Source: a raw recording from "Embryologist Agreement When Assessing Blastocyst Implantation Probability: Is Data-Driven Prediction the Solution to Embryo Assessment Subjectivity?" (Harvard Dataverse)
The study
143 recordings, each of one human IVF embryo, were graded for implantation probability by embryologists and by a model, to study agreement between assessors. There are no treatment or control groups. The grade and outcome of this embryo are not given.

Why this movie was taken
It is one recording of the collection, not chosen for what it shows, and may be uneventful. A living embryo sits in a round culture microwell of a time-lapse incubator (EmbryoScope-type, inferred); the large ring is the well wall. Grey is label-free transmitted light at one focal plane, so structures out of focus may be missed and no molecule is marked. 480 frames, about 15 min apart (slightly uneven), from 0.2 to 120.0 h on the instrument's clock; clock zero is not stated (inferred: insemination). Frame 100 = 25.0 h, 200 = 50.0 h, 300 = 75.0 h, 400 = 100.0 h. No stimulus or treatment is recorded; insemination method, culture conditions and pixel size are unknown. Made from compressed video, shrunk to 360 px, corner labels blanked, fixed contrast, no registration. Abrupt whole-field changes of position, focus or brightness are probably from the instrument or dish handling.

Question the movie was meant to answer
How does this embryo change over the recording, and when does each visible change occur?

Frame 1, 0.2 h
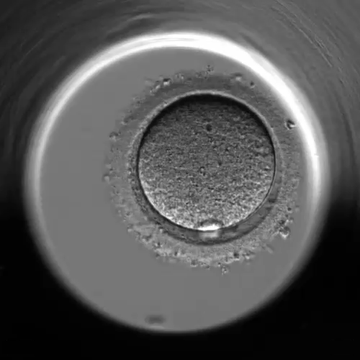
This is a single human egg, at or just after insemination if the clock starts there, and it is still one undivided cell. Its cytoplasm is evenly granular, packed with the maternal organelles, mRNA and protein that must run the first divisions before the embryo's own genome takes over, in human embryos mainly around the four- to eight-cell stage. The thick zona pellucida surrounds it, with a ragged outer face probably carrying remnants of corona or cumulus cells. A fluid-filled perivitelline space separates cell from zona, widest on the side where a small refractile body sits against the egg surface. That body is probably the first polar body, which would mean meiosis is paused at metaphase II, but one focal plane cannot settle its identity.

No pronuclei are visible, as expected so early, so this frame cannot show whether a sperm has activated the egg. The nearly bare zona this early would suit ICSI, which requires stripping the cumulus, but that is a guess.

In normal development, the egg finishes meiosis, forms and dissolves two pronuclei, cleaves without growing, compacts, and pumps fluid into a blastocyst cavity by about day five. The recording tests whether, and when, this embryo passes each step.

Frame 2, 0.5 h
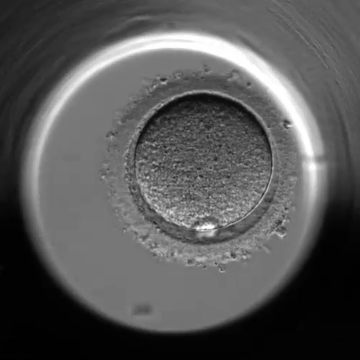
The egg has not visibly changed in this quarter hour. It is still one round cell with no pronuclei, the perivitelline space is about as wide as before, and the small refractile body keeps its place against the egg surface, with no second body beside it. The egg shifted together with its well, so that movement is not its own.

The small dark inclusions seen in the cytoplasm at 0.2 h are no longer distinct. They may have drifted out of the focal plane, or the focus may have shifted slightly, so this is not evidence of cytoplasmic reorganisation.

This stillness does not argue against activation. In other human eggs, sperm-triggered calcium oscillations can begin without altering the outline, and the second polar body usually appears a few hours after insemination. If this egg has been activated, its spindle and cell-cycle proteins may already be changing, but unlabelled light would not show it.

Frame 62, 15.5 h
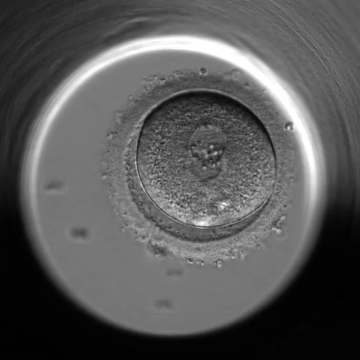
The egg has been activated and is now a zygote with two pronuclei, which points to normal fertilisation, one presumably maternal and one from the sperm. A second refractile patch appears beside the first within a quarter hour, by 1.7 h, and stays over the egg for hours while it shifts and dims. It is probably the second polar body, which would mean the egg has completed meiosis, although extrusion itself was not caught.

A faint round area near the centre at 5.5 h is a clear pronucleus by 6.0 h. A second one lies against it by 6.5–7.0 h, and both enlarge through 15.5 h, as expected when nuclear import swells them while the chromatin decondenses and, probably, DNA replicates. In other human zygotes, a microtubule aster from the sperm centrosome and dynein draw the pronuclei together; that machinery is invisible here.

The nucleolar precursor bodies are spread through the larger pronucleus at first but mostly gathered at the shared border by 13.0–15.5 h. In other zygotes, chromatin clusters with them there, bringing the parental genomes close before the first spindle forms. The pronuclear envelopes remain intact, so mitosis has not visibly begun.

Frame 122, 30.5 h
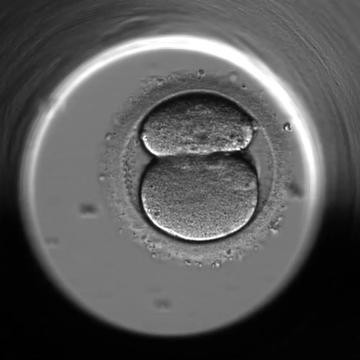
The zygote completes its first mitosis and becomes a two-cell embryo. Both pronuclei persist at 18.7 h and are gone at 19.0 h, so their envelopes broke down in that quarter hour, leaving a smooth, evenly granular cell for about two hours. In other human zygotes, Cdk1 drives this breakdown and frees the parental chromosomes for spindle assembly, then an actomyosin ring cuts the cell. Here the cell loses its round outline at 20.7 h, an indentation marks one side at 21.0 h, and two overlapping cells are present by 21.2 h, so cytokinesis takes roughly half an hour.

The daughters first overlap widely and then rearrange. From 25.5 to 30.5 h their contact becomes broader and straighter, probably through cortical tension and adhesion. They stay two, as expected of a long second cycle. The upper cell looks smaller, but tilt or focal plane could exaggerate that. Small granular bodies beside the contact may be polar bodies or fragments. No nucleus is clear at 30.5 h, so cell-cycle phase and correct chromosome segregation remain unknown.

The nucleolar precursor bodies are more spread at 18.0 h in the larger pronucleus, so their earlier gathering was not held unchanged until breakdown.

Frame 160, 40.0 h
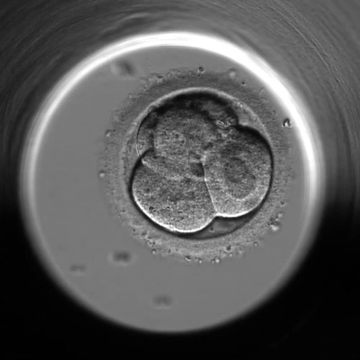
The embryo completes its second cleavage and now appears to be a four-cell embryo, though overlapping cells make the count less certain. The larger cell goes first: a furrow notches it at 32.0 h and its two daughters are separate by 32.2 h, giving a three-cell embryo. The smaller sister is still undivided but indented at 32.7 h and has divided by 33.0 h, so the two divisions run about three-quarters of an hour apart. In other embryos, small differences in when Cdk1 activates produce such a lag.

The daughters sit at different depths, consistent with division planes turned relative to each other. They are rounded at 33.0–33.7 h, then press together and blur by 35.2 h, probably as cortical tension relaxes after cytokinesis. Their outlines stay distinct through 40.0 h with a small gap between them, so this is not compaction.

Round areas inside two cells, clearest from 38.5 h, may be interphase nuclei, but cell overlap or clustered organelles could create the larger one. No further division is visible, suggesting the third cell cycle is under way. Granular material remains beside the cells, either polar bodies or small fragments.

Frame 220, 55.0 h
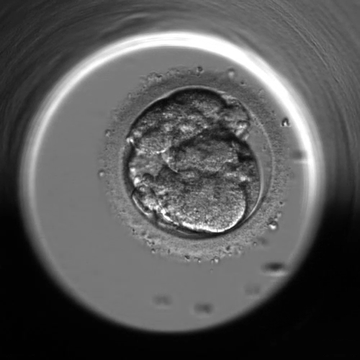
The embryo starts its third round of cleavage out of step, then enters a disorderly phase of blebbing and fragmentation. One of the four cells divides first: it is whole at 43.0 h and two rounded daughters are separate by 43.2 h, making five cells. The round area it contained disappears with that division, so it probably went through mitosis. The daughters flatten against each other by about 45 h. A second cell, a single broad oval at 46.7 h, is replaced by two rounded cells at 47.0 h, making at least six. A lag of nearly four hours between these divisions shows that the cell cycles have drifted apart.

A third cell ruffles and blebs from 46.7 h beside a deep cleft, and by 47.5 h clear blebs bulge into the perivitelline space. Blebs form where cytoplasmic pressure pushes membrane off a weakened actomyosin cortex, and mitotic cells are prone to this. By 50.0 h the embryo is many-lobed, and small bodies persist on that side through 55.0 h, so some blebs have probably become fragments.

At 55.0 h one large cell sits beside smaller profiles, suggesting unequal or lagging cleavage, but I cannot count cells further or tell small blastomeres from anucleate fragments. Internal boundaries remain visible, so the closer packing is not clear compaction. Fragmentation removes cytoplasm from blastomeres, but embryos can survive some of it.

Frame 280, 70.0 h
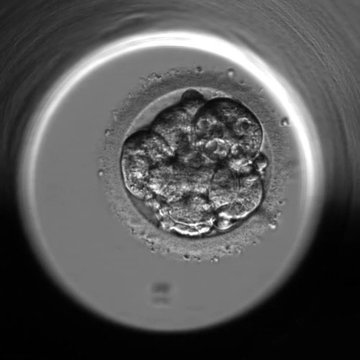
The embryo keeps cleaving, slowly and unevenly, and ends as more and smaller cells among fragments. At 57.5–58.0 h several large rounded cells sit among smaller ones, so some blastomeres have lagged behind the others. The largest is whole and broad at 58.2 h and shows two lobes parted by a cleft at 58.5 h, so it has most likely just divided. Whether this is a late third cleavage or a fourth one cannot be traced through the overlap. Clear, cytoplasm-poor blebs form beside it at the same time, as the actomyosin cortex is remodelled around mitosis.

At 62.5 h the cells press along a long straight border, but by 67.5 h separate rounded cells and deep clefts are back. That closeness was therefore transient, not compaction, which in other human embryos needs sustained E-cadherin adhesion and cortical actomyosin tension, usually later.

At 70.0 h the cells remain unequal, and I cannot count them reliably. Several smooth round bodies lie in or over one large cell; they could be vacuoles, multiple nuclei or overlying fragments. Vacuoles or multinucleation would suggest stress or faulty division, but the cells' continued reshaping argues against general arrest.

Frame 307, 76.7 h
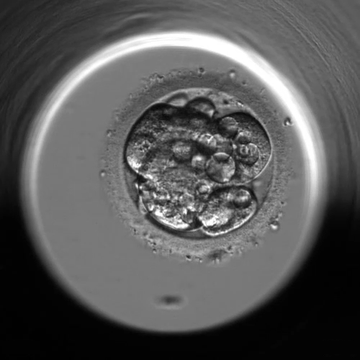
The embryo is pressing some of its cells together while one large blastomere becomes filled with what are probably vacuoles. Of the readings I left open at 70.0 h, vacuoles now fit best: from 72.2 h the smooth round bodies are sharper, vary widely in size and mostly stay within that cell's outline. Multiple nuclei would probably be more uniform, though overlying fragments remain possible. The largest body seems to enlarge until 75.7 h, perhaps by fluid uptake or fusion of vesicles, and looks somewhat smaller at 76.7 h. A similar body now lies in or over a neighbouring cell. In other human embryos, late extensive vacuolation is linked to poorer blastocyst formation.

The cells opposite flatten into one smooth outline by 71.2 h and largely keep it, possibly partial compaction through stronger adhesion and cortical tension. The vacuolated cell and its neighbour are separated by a deep cleft at 76.7 h, so compaction is incomplete. Blebs still change shape at the embryo's edge, and no clear division is visible.

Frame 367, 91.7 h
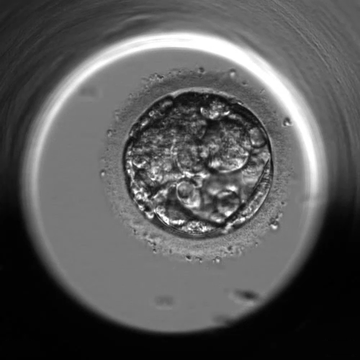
The embryo compacts into a morula and then begins to form a blastocyst. From 79.2 to 81.7 h the clefts become shallower and most cells merge into one mass, with one lobe the last to be drawn in; by 84.2 h the outline is nearly round. In other human embryos, cortical actomyosin tension and E-cadherin adhesion drive this. Small bodies remain outside the mass, probably excluded fragments.

Clear spaces open on one side by 85.7 h, and by 86.2–87.2 h the embryo fills most of the zona. Between 87.2 and 87.5 h it abruptly shrinks away from the zona on that side and the spaces close, a collapse best explained by fluid escaping through a junction not yet sealed. Recovery is slow: clear spaces return from about 89 h, and the embryo refills the zona only at 91.2–91.7 h, around a clear cavity bounded partly by a thin, flattened cell layer, probably early trophectoderm. Na⁺/K⁺-ATPase-driven fluid transport behind resealed tight junctions would explain this. Round bodies in or over the cavity may be cells or fragments; an inner cell mass is not yet certain.

The more uniform, granular round bodies at 79.2–81.7 h could be nuclei, so my vacuole reading is less secure; any vacuolation did not prevent cavitation.

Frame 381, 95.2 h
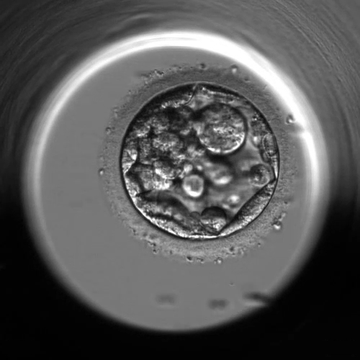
The embryo is now a blastocyst whose cavity is expanding, which supports the earlier reading of cavitation. At first the wall slackens: at 92.2–92.7 h outer cells on the cavity side round up and shallow gaps open under the zona, probably a small leak of fluid. By 93.5 h the wall is smooth and pressed to the zona again. Continued ion pumping, with water following behind tight junctions, probably drives the recovery and growth: fluid spreads around the large round cell, opening a space beside the outer wall at 93.0 h that widens through 94.7 h. The embryo's diameter grows by roughly 6%, mostly after 93.5 h, and the zona becomes slightly thinner, as expected if fluid pressure stretches it.

The outer cells flatten against the zona and meet at sharp corners, consistent with tense trophectoderm joined by strong junctions. Opposite the clearest fluid, a cluster of cells separates into distinct lobes; it could include inner cell mass, but it is loose and overlaps the wall. The large granular cell stays spherical and undivided for hours, making mitotic rounding unlikely; it may be a poorly integrated blastomere. Smaller bodies shift within the cavity, probably loose cells or fragments enclosed during compaction.

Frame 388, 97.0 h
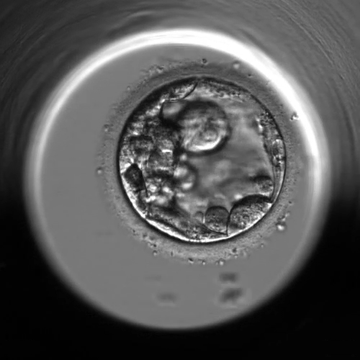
The blastocyst keeps expanding, and its cavity becomes one continuous fluid space. The embryo's diameter grows by about 6% in under two hours, with no collapse, and the zona thins a little further. This rate implies that fluid transport is outpacing leakage, so the trophectoderm seal is probably holding.

As the cavity opens, the large round cell and the loose bodies shift toward the cell cluster on one side, and by 97.0 h the cluster lies closer to the wall. Fluid pressure, residual adhesion or both could carry them there. This arrangement makes an inner cell mass on that side more plausible, but the cluster remains lobed and mixed with possible fragments.

Across the cavity, one wall cell changes its inner face from straight at 95.7 h to convex by 96.7 h and domed at 97.0 h, still meeting its neighbour at a sharp border. It may be rounding for mitosis, but I see no chromosomes or furrow; local loss of tension or a focal shift could also explain it.

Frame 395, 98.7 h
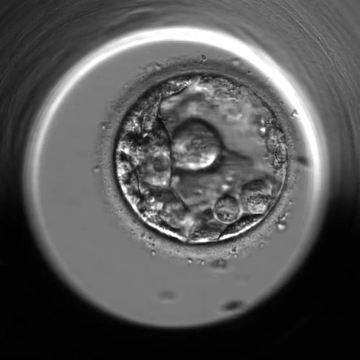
The blastocyst keeps its expanded cavity, and a trophectoderm cell opposite the cluster probably divides. The domed wall cell is still one body at 97.2 h; by 97.5 h a boundary cuts across it, and by 97.7 h a rounded body projects into the cavity above a lower, flatter cell that stays in the wall. That order fits mitotic rounding followed by a division turned toward the cavity, pushing one daughter inward, although a cell sliding in from another depth would look similar. The smaller round body already beside it is lifted off the wall at the same time, and the two projecting bodies then separate slightly, so both are weakly attached. The remaining wall cell flattens by 98.7 h, as expected when cortical tension relaxes.

The cell cluster gathers into a more coherent group with a smoother face toward the fluid. By 98.2 h one of its cells shows a round, nucleus-like body, and by 98.7 h the lobed surface has become a nearly continuous border, probably through stronger adhesion and cortical tension. This strengthens the case for an inner cell mass, but overlying trophectoderm could look similar. The large round cell stays undivided and moves along the cluster, mostly after 98.2 h, so it is probably only loosely attached.

The embryo's diameter grows only about 3%, slower than before. With no collapse, the trophectoderm seal probably still holds.

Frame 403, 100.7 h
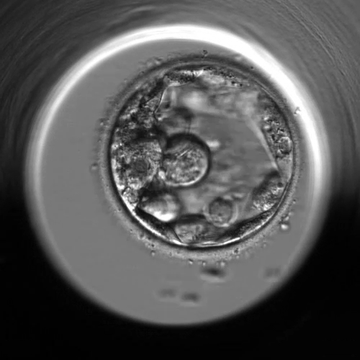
The blastocyst speeds up its expansion: its diameter grows about 8% over two hours, roughly half of it after 100.0 h, and the zona thins markedly. Fluid entry probably exceeds leakage again behind sealed trophectoderm junctions. By 100.5–100.7 h the wall opposite the cluster shows a straight, taut inner face, as stretching should produce, although a nearby wall cell bulges inward.

The cluster does not keep the smooth border I saw at 98.7 h. A rounded cell stands out from its lower end by 99.0 h, and a deep notch separates it from the central lobe by 100.5 h. That weakens my reading of increasing cohesion. The central lobe, with a nucleus-like body at 100.7 h, remains a plausible inner cell mass.

The large round cell loses a pointed extension into the cavity between 99.0 and 99.7 h, then sits against this lobe. The extension may have been a tether that retracted or broke, or an out-of-focus neighbour. The cell still shows no furrow.

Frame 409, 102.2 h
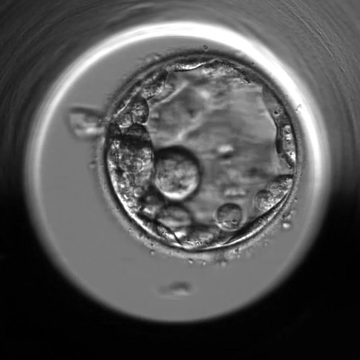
A trophectoderm cell in the wall opposite the cluster probably divides. It is one thick, lens-shaped cell at 101.0–101.2 h, but two domed cells meet at a deep cleft by 101.5 h, and both flatten by 102.2 h. That sequence fits mitotic thickening, cytokinesis and respreading as cortical tension relaxes, adding cells to the stretching wall; chromosomes are not visible, and the furrow was not caught in progress. So the straight inner face at 100.7 h may have belonged partly to a cell preparing to divide, not simply a taut wall.

Outside the zona beside the cluster, a small body appears at 101.0 h, stays attached, changes shape and enlarges. It may be cytoplasm or cell material herniating through a narrow breach, the start of hatching, though adherent debris remains possible.

The embryo widens only about 3%, without collapse. The cluster flattens into a smoother oval against the wall, while the undivided round cell slides along it.

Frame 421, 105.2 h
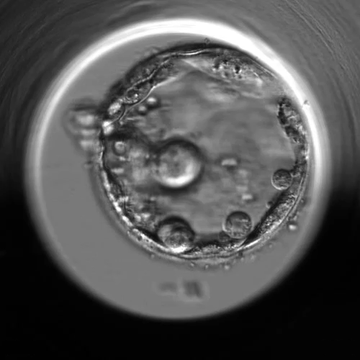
The blastocyst resumes faster expansion, widening about 7–8% in three hours without collapse, so fluid entry still exceeds leakage. The zona thins further, and the trophectoderm is drawn into long, thin stretches between thicker cell bodies, as expected when a limited number of cells covers a growing surface.

The body outside the zona rounds by 103.7–104.2 h, then becomes lobed and blurred. From about 104.0 h the trophectoderm on both sides of its base tapers toward a bright, refractile plug lying at the point of attachment. That, with its changing shape and persistent attachment, favours cell material being squeezed through a narrow breach over loose debris, although I still cannot trace continuous cytoplasm through the zona.

The cluster loses its sharp, smooth face between 102.7 and 103.7 h. It has probably moved partly out of focus as the embryo turned or stretched, so this does not show dispersal. The large round cell stays beside it, still undivided, and separates from the rounded cell below it. Across the cavity, a smaller body moves along the wall after 104.2 h, supporting weak attachment rather than integration into the epithelium.

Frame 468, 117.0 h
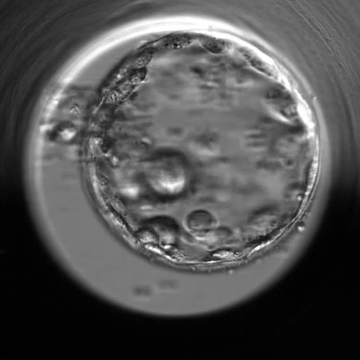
The blastocyst expands further but in pulses, and more material emerges outside the zona, strengthening the case for early hatching. Its diameter shrinks by nearly 3% between about 106 and 108 h, recovers by about 109.5 h, and ends roughly 8–10% larger than at 105 h, with most of the gain after 113.0 h. A second dip of about 3% falls between 115.2 and 116.0 h and is made good within an hour. Fluid pumping therefore outpaces leakage overall, with brief losses probably through strained junctions or the suspected breach, while the cavity never empties. The zona and trophectoderm stretch thinner.

The external body adds lobes by 109.2 h, includes a large rounded one at 111.2 h, and reaches the well wall by 117.0 h. This growth favours cell material squeezing through a narrow breach over adherent debris, although no wide opening is visible and the main embryo remains enclosed.

A trophectoderm cell opposite the cluster bulges at 113.0 h, then is no longer distinct at 115.0 h; mitotic thickening is possible, but no division was caught. The large round cell remains undivided beside the cluster. The cluster is lobed through 113.0 h and too blurred afterward to confirm a compact inner cell mass.

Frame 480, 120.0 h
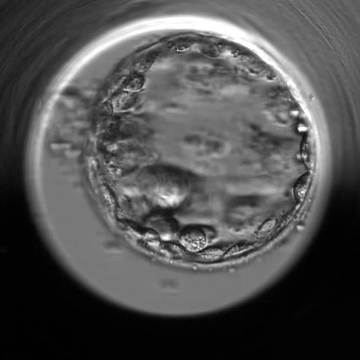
The blastocyst stops growing steadily and pulsates: its diameter falls by about 3% between 117.2 and 117.7 h, regains its former size by about 119.0 h, then falls by 2–3% again by 120.0 h, while the cavity stays open. Fluid probably escapes briefly through a loosened junction or the suspected zona breach, and pumping then refills the cavity once it reseals.

Trophectoderm opposite the cluster, stretched thin until about 118.0 h, domes inward at 118.2–118.5 h, and by 118.7 h two domed cells meet there at a cleft that persists. Because this happens while the embryo is refilling, lower pressure letting cells recoil does not explain it well; mitotic rounding and division is more likely, though chromosomes are not visible. By 120.0 h much of the wall is thicker and scalloped, as expected when the second contraction relieves tension.

A smooth body in the cavity settles against the wall by 118.0–118.5 h, then looks coarsely granular. It may be a degenerating cell or fragment, possibly being engulfed, but focus could expose its contents. The large round cell looks broader and less spherical by 120.0 h; spreading or overlap could explain that.

The material outside the zona shifts without clear growth. The recording therefore ends with an expanded, still-enclosed blastocyst; early hatching and a compact inner cell mass remain unproven.

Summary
One human egg ran the preimplantation programme, dividing maternal cytoplasm without growth and then building a fluid-pumping epithelium. A probable second polar body appeared by 1.7 h, two pronuclei touched by 6.5–7.0 h, and both vanished between 18.7 and 19.0 h. Two cells were present by 21.2 h, three by 32.2 h and probably four by 33.0 h. One cell divided by 43.2 h and another by 47.0 h. From 46.7 to about 78 h the embryo blebbed, fragmented and divided unevenly.

Between 79 and 84 h most cells compacted, probably through E-cadherin adhesion and cortical actomyosin tension, leaving small bodies outside the mass. Clear spaces appeared by 85.7 h; the embryo collapsed abruptly between 87.2 and 87.5 h and refilled the zona only by 91.7 h. The outer cells then flattened into presumed trophectoderm, whose ion transport behind tight junctions would draw in water. Embryo diameter grew by nearly half from 91.7 to 120.0 h, roughly tripling volume if it stayed spherical, while the zona thinned. Expansion was interrupted by small contractions of about 3% near 108, 116, 117.7 and 120 h, as expected when pumping, leakage and wall tension compete.

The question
The movie answers this clearly for the main stages and partly for the finer steps. It shows an undivided egg (0.2 h), two pronuclei (6.5–18.7 h), the first cleavage (21.0–21.2 h), the second (32.0–33.0 h), the first third-round divisions (43.2 and 47.0 h), compaction (79.2–84.2 h), cavitation with one collapse (85.7–91.7 h), and a blastocyst that expands in pulses to 120.0 h. It does not resolve how the second polar body was extruded, or cell counts beyond about six, because overlap and fragments hide them. Inner cell mass identity and hatching remain unproven. One embryo without a given outcome says nothing about implantation or agreement between assessors.

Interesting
A large round cell stayed apparently undivided beside the cavity from about 92 h to the end, while the epithelium stretched around it. It may be an arrested, perhaps aneuploid, blastomere that failed to integrate. I am fairly confident it is poorly integrated, but ploidy is a guess. Single-cell sequencing, with E-cadherin and DNA staining, would test this.

Material outside the zona beside the cell cluster appeared at 101.0 h and grew through 117.0 h, with trophectoderm tapering toward its base. It could be trophectoderm herniating through a small breach, possibly an ICSI puncture, before full hatching. Confidence is moderate, since no wide opening was seen and debris is possible. Focal stacks with membrane and nuclear dyes would show continuity.

The embryo blebbed heavily from about 47 h, yet still compacted and cavitated. Excluding fragments may have preserved enough healthy cells. The recovery is clear; its cause is uncertain. Live membrane and DNA imaging could separate fragments from cells, and comparison across the collection could test whether exclusion predicts cavitation.

